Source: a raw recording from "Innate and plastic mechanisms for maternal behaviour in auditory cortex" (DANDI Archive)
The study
Isolated mouse pups emit ultrasonic distress calls, and virgin females can learn to retrieve them while co-housed with a mother and litter. The authors imaged calcium in excitatory or inhibitory auditory cortex neurons of female mice during tones, pup calls and tempo-morphed calls, to ask how much call sensitivity is innate and how experience and oxytocin shape it.

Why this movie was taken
Mouse NV84 (C57BL/6) is a pup-naive virgin never co-housed, a control for hearing calls under the microscope on three consecutive days; this is day 1. Calls morphed in inter-syllable interval were played; the session label includes 61f, listed as a prototype call. Sound times are not stored, so no brightening can be tied to a sound. One grey panel shows a calcium indicator (type not recorded) in excitatory neurons in vivo; a cell brightens as calcium rises with firing. The clip is 230 frames, 0 to 58.62 s (about 3.9 per second), an excerpt from raw frames 308-541 of 2020. It is a 5-frame (1.3 s) running mean with slight smoothing, so fast events are blurred. Fixed contrast; no motion or bleaching correction; scale unknown; flickering grain is photon noise. The excerpt was not chosen for its content and may be uneventful.

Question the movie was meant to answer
Do excitatory neurons in a pup-naive female change calcium while morphed pup calls are played, and which ones and when?

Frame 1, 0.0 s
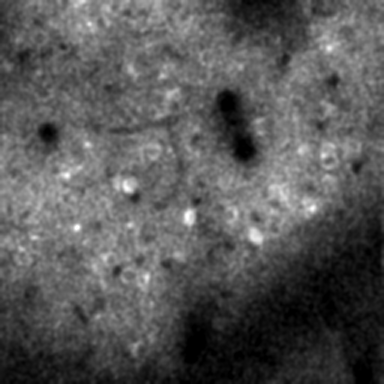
Excitatory neurons of a virgin female's auditory cortex sit here in a dense mesh of their own dendrites and axons, all carrying a calcium indicator. When such a neuron spikes, voltage-gated channels admit calcium, the indicator brightens within a fraction of a second, and pumps and buffers restore baseline over roughly a second or more. Thalamic and local inputs drive these cells while unlabelled inhibitory neurons restrain them, so cortical responses to sound are typically sparse. The experiment asks whether a female with no pup experience already has neurons that respond to pup calls, and whether changing the gaps between syllables alters this.

At this moment most identifiable somata look dim, consistent with low firing. Several are rings, because indicator fills the cytoplasm and is largely kept out of the nucleus. A few compact cells are bright throughout, including two below the large vessel; they may be active, or may simply express heavily with indicator in the nucleus, and one frame cannot separate these. The diffuse glow between somata is neuropil. Blood vessels exclude indicator, leaving dark trunks and thin capillary-like branches; the broad dark flank is probably shadowed by a surface vessel or poorly labelled, so silence there cannot be judged.

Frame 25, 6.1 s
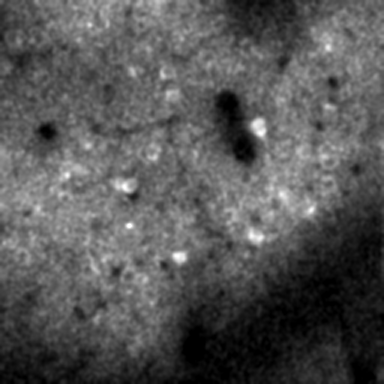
Individual neurons are firing in turn against a mostly quiet network. One of the two compact cells below the large vessel was active: it peaks near 1.8 s, then loses half its excess brightness about every second until it merges with the neuropil near 5 s, as expected when spiking stops and pumps clear calcium. This settles that cell's ambiguity from the first note; its partner stays bright, so heavy expression or sustained firing remains possible there.

The network is not silent around that peak. Between the large vessel and the tissue edge, a small soma and a ring-shaped soma both brighten at 1.3 s, peak near 2 s and have faded by about 3 to 4 s. Their shared onset, with no tissue displacement then, suggests brief bursts from common input, though chance is possible.

By 6.1 s two other somata have lit up, one against the vessel wall and one below the fading cell. Both were faint earlier, and their rise takes about a second or less, though averaging blurs the onset. A burst of spikes probably drove each. Without sound times, none of this is evidence of call tuning.

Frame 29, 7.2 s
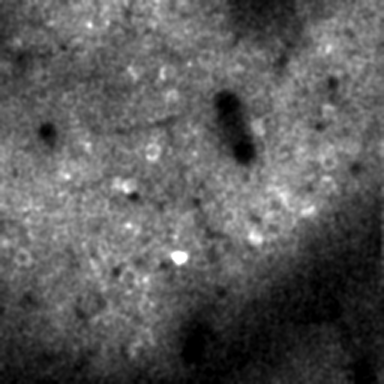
The two recently active neurons now part ways: the one against the vessel wall has stopped firing, or nearly so, while the one below the compact cells has kept adding calcium. The vessel-wall soma holds its brightness until about 6.4 s, then fades close to neuropil level by 7.2 s, faster than the earlier compact cell's two to three seconds. That suggests a brief burst whose calcium was quickly buffered and pumped out. The lower soma reaches the display's ceiling by about 6.7 s and stays there, so continued spiking and a slowly decaying large load look alike.

This mismatch weakens the case for one common drive, though shared input can still evoke bursts of different length in cells with different excitability or inhibition.

A ring-shaped soma near the thin capillary has probably fired too. Its whole outline brightens from about 6.1 s and is at its highest around 7 s, while the tissue as a whole keeps its focus, so calcium entry is a better reading than a new slice. The other compact cell stays bright, and most of the network remains quiet.

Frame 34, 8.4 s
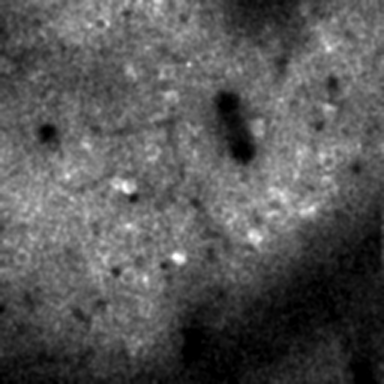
The strongly active neuron below the compact cells is now clearing its calcium, so its spiking has probably stopped or slowed sharply. It stays near the display's ceiling until about 7.7 s, then its bright core shrinks and dims through 8.4 s, though it remains well above the neuropil. Recovery thus lags the vessel-wall neuron by more than a second, as expected if a longer burst left a larger calcium load for pumps and buffers to remove. Saturation hides when the decline really began.

The ring-shaped soma beside the thin capillary also returns to its usual brightness by about 7.9 s. The tissue shows no measurable displacement over this second, so that fade probably reflects clearance of a small, brief calcium load from a few spikes. The persistently bright compact cell changes little. No other soma shows a convincing new transient, and the labelled network remains sparsely active.

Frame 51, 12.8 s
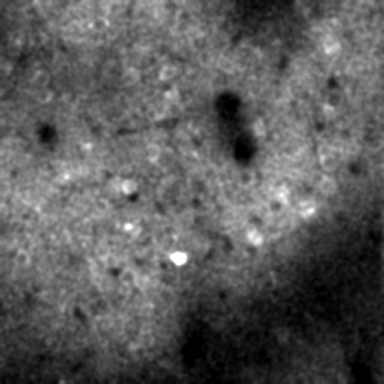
The strongly active neuron finishes recovering and then fires again, while a second neuron has its own calcium transient in between. The first keeps dimming, with a half-time near one second, until it is barely above neuropil by 10.8 s, stays quiet at 12.0 s, then reaches the display's ceiling by 12.5 to 12.8 s. That rapid return fits a new burst reopening calcium channels, and the full decay beforehand confirms that the brightness here reports activity rather than heavy expression alone.

The small soma between it and the persistently bright compact cell rises from faint to intense by 9.2 s, stays high until about 11.8 s, then slowly declines. Repeated spikes probably sustained that plateau. It rose while its neighbour still held roughly half of its own peak signal, and is still fading as the neighbour fires again, so the two transients overlap at both ends. One such sequence does not show inhibition between them, or a response to successive calls.

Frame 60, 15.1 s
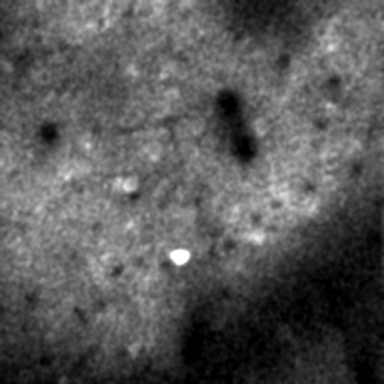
The strongly active neuron probably keeps spiking, or is only slowly clearing a large calcium load, because it stays at the display's ceiling for the whole 2.3 s. Its first transient held that level for about two seconds, and this second bout has already lasted longer without falling, so it is probably longer or more intense. Saturation still hides whether calcium is climbing, level or already falling. The soma's bright area widens slightly by 14.8 s, through more calcium or a wider slice of the cell body.

The small soma that fired before it remains distinct to about 14.3 s, then sinks almost to neuropil by 14.8 s. Clearance after its plateau could account for this, but over the same half second ring-shaped somata blur, a branching capillary sharpens and bright cells beside the dark flank lose definition. Brain motion has therefore probably shifted the imaging plane, making these fades weak evidence of falling activity. No additional neuron shows a convincing new transient, so firing remains sparse.

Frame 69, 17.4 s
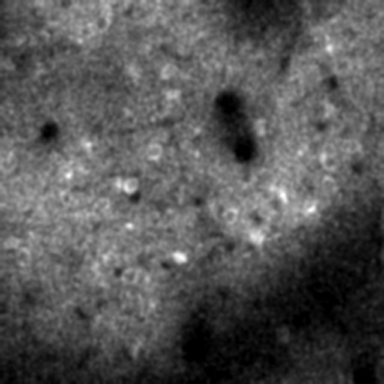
The strongly active neuron is probably now clearing its second calcium load. Its soma stays at the display's ceiling for most of the interval, narrows from about 15.9 s, and drops clearly below the ceiling only between 16.9 and 17.4 s, still well above neuropil. This bout therefore held the ceiling for a little over four seconds, against about two for the first, which fits longer or more intense spiking. Saturation hides when spiking eased, so calcium may have been falling well before the visible drop.

The tissue is also displaced through most of the interval, most strongly around 16 s. From about 15.9 s ring-shaped somata sharpen again, with nuclei distinct, while a branching capillary fades. The sharper bright cells beside the dark flank, and a small soma near the active neuron that brightens over the same period, are thus not convincing new transients. The active neuron's shrinkage may be partly optical too, which supports the earlier suggestion that its widening came from a wider slice. Otherwise, firing still looks sparse.

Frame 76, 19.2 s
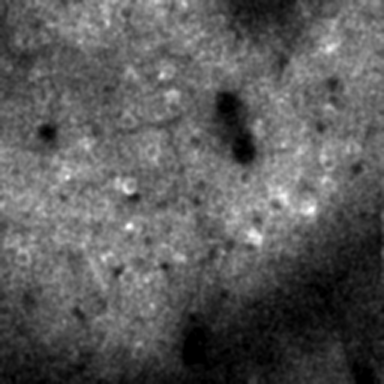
The strongly active neuron has largely cleared its second calcium load, so its spiking has probably stopped or become sparse. Its soma drops steeply from 17.4 to 17.9 s, then more slowly to just above neuropil by 19.2 s, a curve expected when pumps and buffers remove calcium without new entry.

The small soma nearby, active earlier around 9 to 11 s, brightens between 17.7 and 18.9 s. This is weak evidence of firing. The tissue is still settling back from its displacement around 16 s, when this soma was unusually dim, and the rise carries it only slightly above its ordinary brightness, far short of its earlier burst. A few spikes may have added to a return into the imaging plane.

The small soma rose as its neighbour faded here too, but because this second rise may be optical, it does not establish alternation or inhibition between the two cells. A bright cell beside the dark flank also looks larger, and refocusing could explain that.

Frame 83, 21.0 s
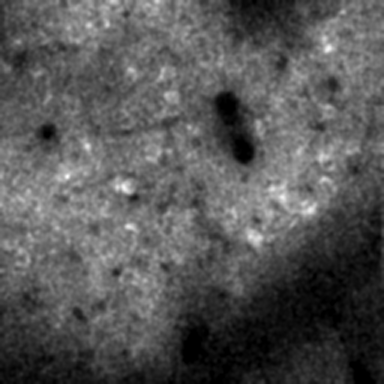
The network shows no convincing new firing here, and the most striking change is probably movement of the brain. Several tiny points light up together at 19.5 s, mostly along one scan row, stay until about 20.5 s and are gone by 20.7 s. That abrupt start and stop matches a displaced or disturbed raw frame carried through the five-frame average, whereas calcium would decay gradually and spiking cells need not share a row.

The strongly active neuron sinks the rest of the way to its resting level by about 21 s, completing clearance of its second load. The small soma near it dims gradually from its modest peak near 19 s to its ordinary brightness by 21.0 s. That would fit clearance after a few spikes, but the earlier rise was itself uncertain, so this adds little. Bright cells along the flank persist, with no clear transient, which leaves the labelled population close to rest.

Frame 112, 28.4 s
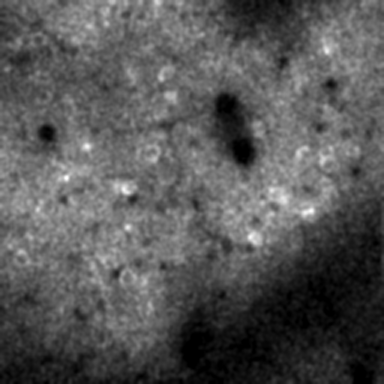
The neuron against the vessel wall very probably fires a second, smaller burst, the clearest new transient in these seven seconds. Its soma is faint to 24.3 s, stands out from the neuropil by 24.6 s, peaks near 25.6 s, then sinks back over the next one to two seconds. That course fits brief calcium entry followed by pumping and buffering, and matches the brief transient seen near 6 s. Nearby somata do not brighten with it and the tissue holds its focus, so activity explains the change better than a new slice.

The small soma below the compact cell stays visible as a compact, weaker spot at its ordinary brightness, consistent with little or no further firing. The strongly active neuron shows no third bout, so its earlier bursts were not part of a steady rhythm. The persistently bright compact cell changes little.

By 28.4 s several somata show crisp rings around dark nuclei. Their bodies do not brighten, so these rings report indicator kept out of the nucleus, not shared firing.

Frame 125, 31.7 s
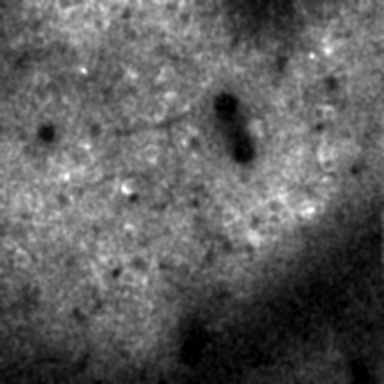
The labelled somata stay near rest, with no convincing new burst in these three seconds. A thin capillary and several ring-shaped somata vary slightly in sharpness, but from about 30 s the tissue shows no measurable displacement, so most of this is probably photon noise and says little about the neurons.

Tiny bright points, much smaller than somata, are the exception. Two appear together by 30.5 to 30.7 s, one beside the large vessel and one farther away toward the tissue edge. Both last a little over a second, about the length of the averaging window, so the underlying flashes were probably shorter than a second. A third rises elsewhere as they dim by 31.7 s. Boutons or dendrites with brief calcium entry could do this, as could small objects crossing the plane, and nothing here separates the two.

The vessel-wall neuron is only marginally brighter near 30 s, far below its two bursts, so firing there is unproven. The strongly active neuron shows no third bout.

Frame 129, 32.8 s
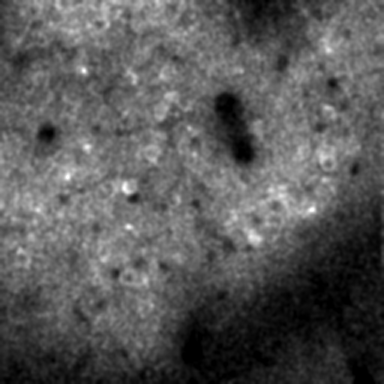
No neuron shows a convincing new burst, and the network stays near rest. Ring-shaped somata with dark nuclei look a little clearer and the thin capillary a little fainter by 32.8 s, but any displacement is at the limit of what can be told from noise. Such scattered changes are not evidence of shared calcium entry.

The vessel-wall neuron stays close to its resting level, which leaves the slight brightening near 30 s unconvincing as firing. The persistently bright compact cell looks like a crescent and then fills out, probably through noise or a slightly different slice of its cytoplasm. The small soma below it stays within its ordinary brightness.

One tiny bright point does change: absent at 31.0 s, it climbs to a peak near 32.3 s and is already dimming by 32.8 s. It is therefore not a stable structure. A bouton or dendrite with brief calcium entry is one reading, and a small object passing through the plane is another.

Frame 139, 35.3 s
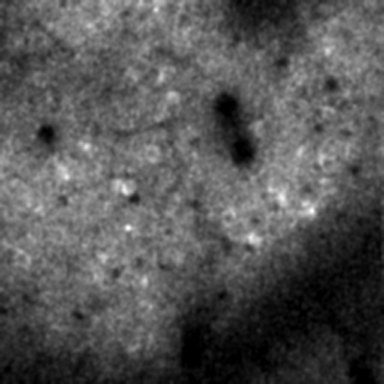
No neuron shows an unambiguous burst here. A neuron touching the persistently bright compact cell rises from an unusually faint level at 32.8 s to a modest peak near 34.8 s, then eases by 35.3 s. A few spikes admitting calcium could do this, but the peak lies within that cell's ordinary range, so it is weak evidence of firing.

A small spot between the compact cell and the large vessel is a little more convincing. It stands out from 33.8 s, is brightest around 34.3 to 34.6 s and has mostly faded by 35.3 s, while the tissue holds its position. It is smaller than most somata, so it may be a dendrite, or the edge of a cell body, with brief calcium entry.

The small soma below the compact cell stays compact and bright at about its usual level, so labelling or slowly changing calcium explains it better than a new burst. The capillary and rings vary only as much as noise allows. The rest of the network shows no clear transient.

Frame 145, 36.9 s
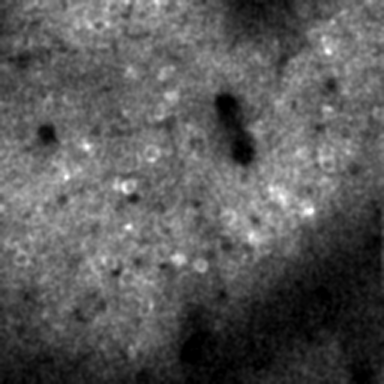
The strongly active neuron below the compact cells begins a third bout after about 16 seconds at rest, and this time an adjacent neuron fires with it. Neither stands out from the neuropil at 36.3 s. Both emerge at 36.6 s and are brighter by 36.9 s, the familiar soma as a compact patch and its neighbour, toward the dark flank, as a disc with a brighter rim, because its nucleus largely excludes indicator. Spikes opening calcium channels produce such a rise, and the tissue holds its position across it, so a plane change is an unlikely cause.

The neighbour did not brighten clearly during the first two bouts, so the two cells are not always driven together. Shared input on this occasion could explain the common onset, and so could chance.

The persistently bright compact cell now shows a darker centre inside a bright rim, so its nucleus also largely excludes indicator. That weakens the first note's idea of nuclear filling, leaving strong cytoplasmic expression or sustained calcium.

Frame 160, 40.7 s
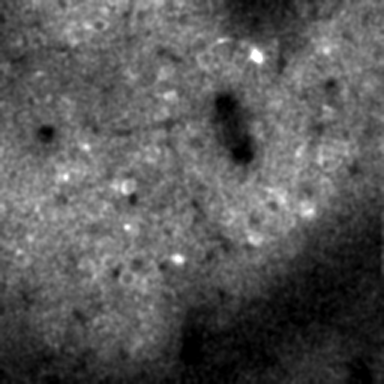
The strongly active neuron completes its third bout, its adjacent partner has already recovered, and a new neuron fires near the far end of the large vessel, beside another vessel shadow. The strongly active soma holds the display's ceiling from about 37.6 to 39.9 s, roughly as long as in its first bout, then narrows but is still bright at 40.7 s, as expected if spiking has eased and pumps are clearing a large load. The partner peaks near 37.6 s and merges with neuropil by 38.9 s. Since the tissue holds its focus, a shorter burst is the best reading of that fade, so the two cells shared an onset but not a duration.

The new soma is faint at 38.9 s, begins to rise by 39.2 s, is saturated by 39.9 s and stays so at 40.7 s, implying strong calcium entry. A short thin streak near it brightens and peaks with it, so it may be one of that cell's neurites, though no connection is visible. Firing remains sparse and staggered.

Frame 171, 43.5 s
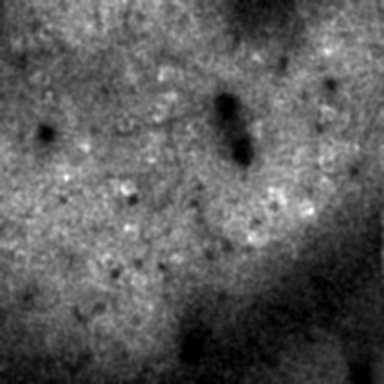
Two neurons are clearing calcium after their bursts, and no other cell shows a convincing new transient. The soma near the far end of the large vessel leaves the display's ceiling between 41.2 and 41.7 s, then dims more slowly to just above neuropil by 43.5 s, with a half-time near 1.2 s. This steep-then-shallow decay fits pumps and buffers removing calcium once spiking has stopped or become sparse. The strongly active neuron fades in parallel from its third bout, falling quickly to 41.7 s and almost merging with neuropil by 42.5 s. Its burst began earlier, so the near-simultaneous recoveries need not share a cause.

The streak beside the first soma is nearly gone by 41.2 s, while that soma is still bright. This fits a thin neurite, whose large surface for its volume should help it clear calcium sooner than the cell body.

The tissue holds its position through both decays, so they are reliable signs of falling calcium. Both cells have returned close to rest by 43.5 s.

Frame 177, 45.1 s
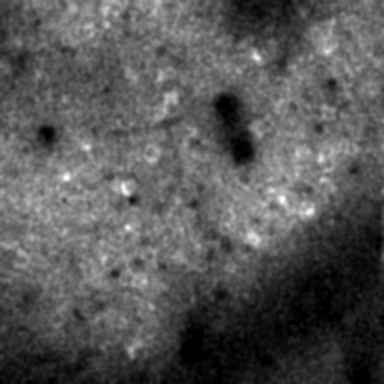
The neuron beside the other vessel shadow, which fired strongly near 40 s, brightens again and may be starting a weaker burst. It is faint to about 44.3 s, then rises over roughly half a second and is still bright at 45.1 s, a course that a few spikes admitting calcium could produce. The nearby streak that lit up with it before brightens only slightly.

The brain shifts from about 43.8 to 44.8 s, however, with a small sideways displacement and a change in the appearance of the whole field. A cell between the persistently bright compact cell and the vessel changes outline, and a diffuse patch near the dark flank condenses into a bright spot over the same period. Such scattered changes fit new slices through the tissue better than shared firing, so the soma's rise may be partly optical.

The compact cell keeps its bright crescent, as expected for indicator-filled cytoplasm beside a nucleus. The strongly active neuron shows no new bout, so activity still looks sparse.

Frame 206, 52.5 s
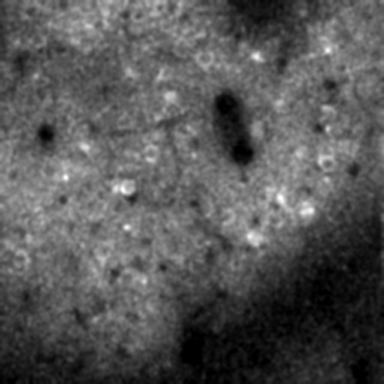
Two neurons that were active before very probably fire again. The neuron touching the persistently bright compact cell is faint to 47.6 s, peaks at 48.6 to 48.9 s and is back at its usual brightness by about 49.9 s, a brief burst with quick clearance; a smaller rise near 51.2 s is weak evidence of more spikes. The neuron beside the other vessel shadow fades by 46.3 s, sinks close to neuropil by about 49 s, then brightens from 51.2 s to a clear peak at 52.0 s and is already dimming at 52.5 s. The short streak near it brightens with it again, as a neurite of the same cell would. The tissue holds its position through these events, so calcium explains them better than new slices.

A small soma far from the large vessel is also bright from 45.1 to about 47 s and then fades, probably after firing of its own.

A soma near the dark flank is bright from 48.9 to 49.9 s. Its abrupt start and stop match the averaging window and show little decay, so a very brief event or a noisy frame are both possible. A tiny point near 51 s is too isolated to interpret.

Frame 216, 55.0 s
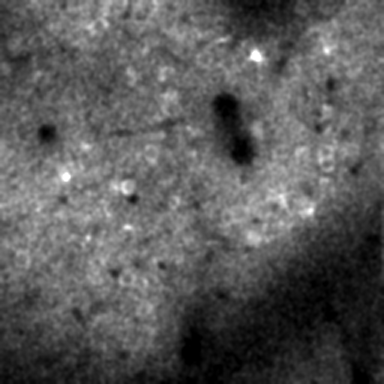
The neuron beside the other vessel shadow fires another strong burst, matching its burst near 40 s. It dims from 52.5 to 53.8 s, is still weak at 54.3 s, then brightens sharply by 54.5 s and reaches the display's ceiling by 54.8 to 55.0 s, as expected when a run of spikes admits calcium. The tissue holds its position through 54.0 s, so a plane change is an unlikely cause of so sharp a rise. Its earlier, weaker peak near 52 s came only two to three seconds before, so the cell is firing repeatedly.

The short process nearby brightens at 55.0 s too. It has now risen with this soma on several occasions, which makes it probably one of the cell's own neurites, although no connection is visible in this plane.

A small bright spot on the far side of the compact cell enlarges at 55.0 s, possibly through its own calcium entry. The neuron touching the compact cell stays near its usual brightness. Bright cells by the dark flank show no change beyond noise.

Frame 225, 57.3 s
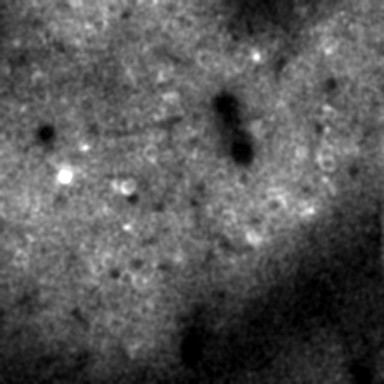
The small bright spot beyond the compact cell now shows itself to be a strongly firing neuron, confirming the calcium entry suspected at 55.0 s. Its bright core widens from 55.3 to 55.8 s, gains a surrounding glow, and holds the display's ceiling until about 56.8 s, as a sustained run of spikes would produce. By 57.3 s it narrows slightly, so spiking may be easing, though saturation hides the true peak. The glow could be its proximal dendrites or out-of-focus light.

The neuron beside the other vessel shadow is clearing calcium meanwhile: it stays saturated to about 55.8 s, then shrinks and dims, remaining above neuropil. These bursts overlap but are staggered, which does not establish shared drive.

A thin process above the active neuron is visible from 55.8 to 56.6 s, without a clear connection to it. Rings sharpen from about 56.3 s, indicating a plane shift, but the large rise comes first and neighbouring cells change little, so firing is the better explanation.

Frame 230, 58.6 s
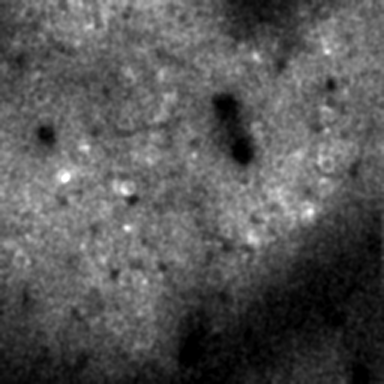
The two most recently active neurons are both clearing calcium, so spiking has probably stopped or become sparse in each. The strongly firing neuron beyond the compact cell shrinks steadily from 57.3 s, leaving only a small core near the display's ceiling and a fainter glow by 58.6 s. The neuron beside the other vessel shadow, which fired first, fades to a weak spot. This staggered recovery fits pumps and buffers removing loads that began at different times.

The plane shifts again around 58.1 s: a ring-shaped soma near the thin capillary blurs into a pale patch, and a bright cell beside the dark flank becomes more compact, so that change is weak evidence of firing. Both fades start before this shift, though it may exaggerate their ends. The compact cell and the small soma below it change little.

The clip ends with sparse, staggered activity in this pup-naive female; without sound times, none of it can be assigned to calls.

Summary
Excitatory auditory cortex neurons admit calcium through voltage-gated channels when they spike, then clear it with buffers and pumps; the indicator follows that cycle. In this pup-naive female, most labelled neurons stayed near baseline while a few fired in repeated, staggered bursts. A compact cell below the large vessel peaked near 1.8 s and then cleared its calcium, as two somata between the vessel and the tissue edge fired briefly. The neuron below it fired three times, from about 6, 12.5 and 36.6 s, holding the display's ceiling for roughly two, four and two seconds; an adjacent ring-shaped neuron clearly joined only the third bout. A small neighbour fired around 9–12 s. The vessel-wall neuron fired near 6 and 25 s. A neuron beside another vessel shadow was dim until 39 s, then burst strongly from 39.4 and 54.5 s and more weakly near 52 s, with an uncertain rise near 45 s. The neuron touching the persistently bright compact cell fired near 48.7 s, and one beyond that cell burst from 55 s. Brain motion displaced the tissue clearly around 14.6–17 s and more mildly near 44 and 55–56 s; the main bursts do not depend on it.

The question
The movie answers this partly. Some excitatory neurons in this pup-naive female do change calcium during the session. The clearest is the neuron saturated at 15.1 s, which is inconspicuous at 0.0 and 31.7 s and saturated again at 38.7 s. Strong later cases are the neuron beside the vessel shadow (39.9 and 55.0 s) and the one beyond the compact cell (55.0–58.6 s), still bright in the last frame. The movie cannot show that calls caused any of this, or whether inter-syllable interval mattered, because sound times are missing. Spontaneous firing fits equally well; such activity occurs in awake mouse auditory cortex, where cells with correlated activity tend to lie close together [PMC6968873]. Quiet cells cannot be called unresponsive, since weak or fast transients may be lost to averaging and noise.

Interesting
1. Two adjacent neurons began firing together at 36.6 s, yet one of them had burst twice before without a clear response from the other. Their inputs may be partly shared, or the coincidence may be chance. Confidence is high in the shared onset, low about the cause. Test by correlating motion-corrected traces over the full recording and aligning them to sound times.

2. A thin streak brightens with the neuron beside the vessel shadow, clearly near 40, 52 and 55 s, and fades sooner than the soma. In another recording of this field that day (rec_15981200) the two are active together again. It is probably that cell's neurite. Confidence is moderate, since no connection is visible. Test with a volume stack or sparse labelling.

3. Activity clusters in time within single cells: the neuron beside the vessel shadow was dim for 39 s, then fired at least three times in 16 s. Stimulus blocks, arousal or movement could do this; in other work locomotion has diverse effects on auditory cortex neurons [PMC10499203]. Confidence is high in the repeats, low about the cause. Test with sound times, pupil tracking and body video.

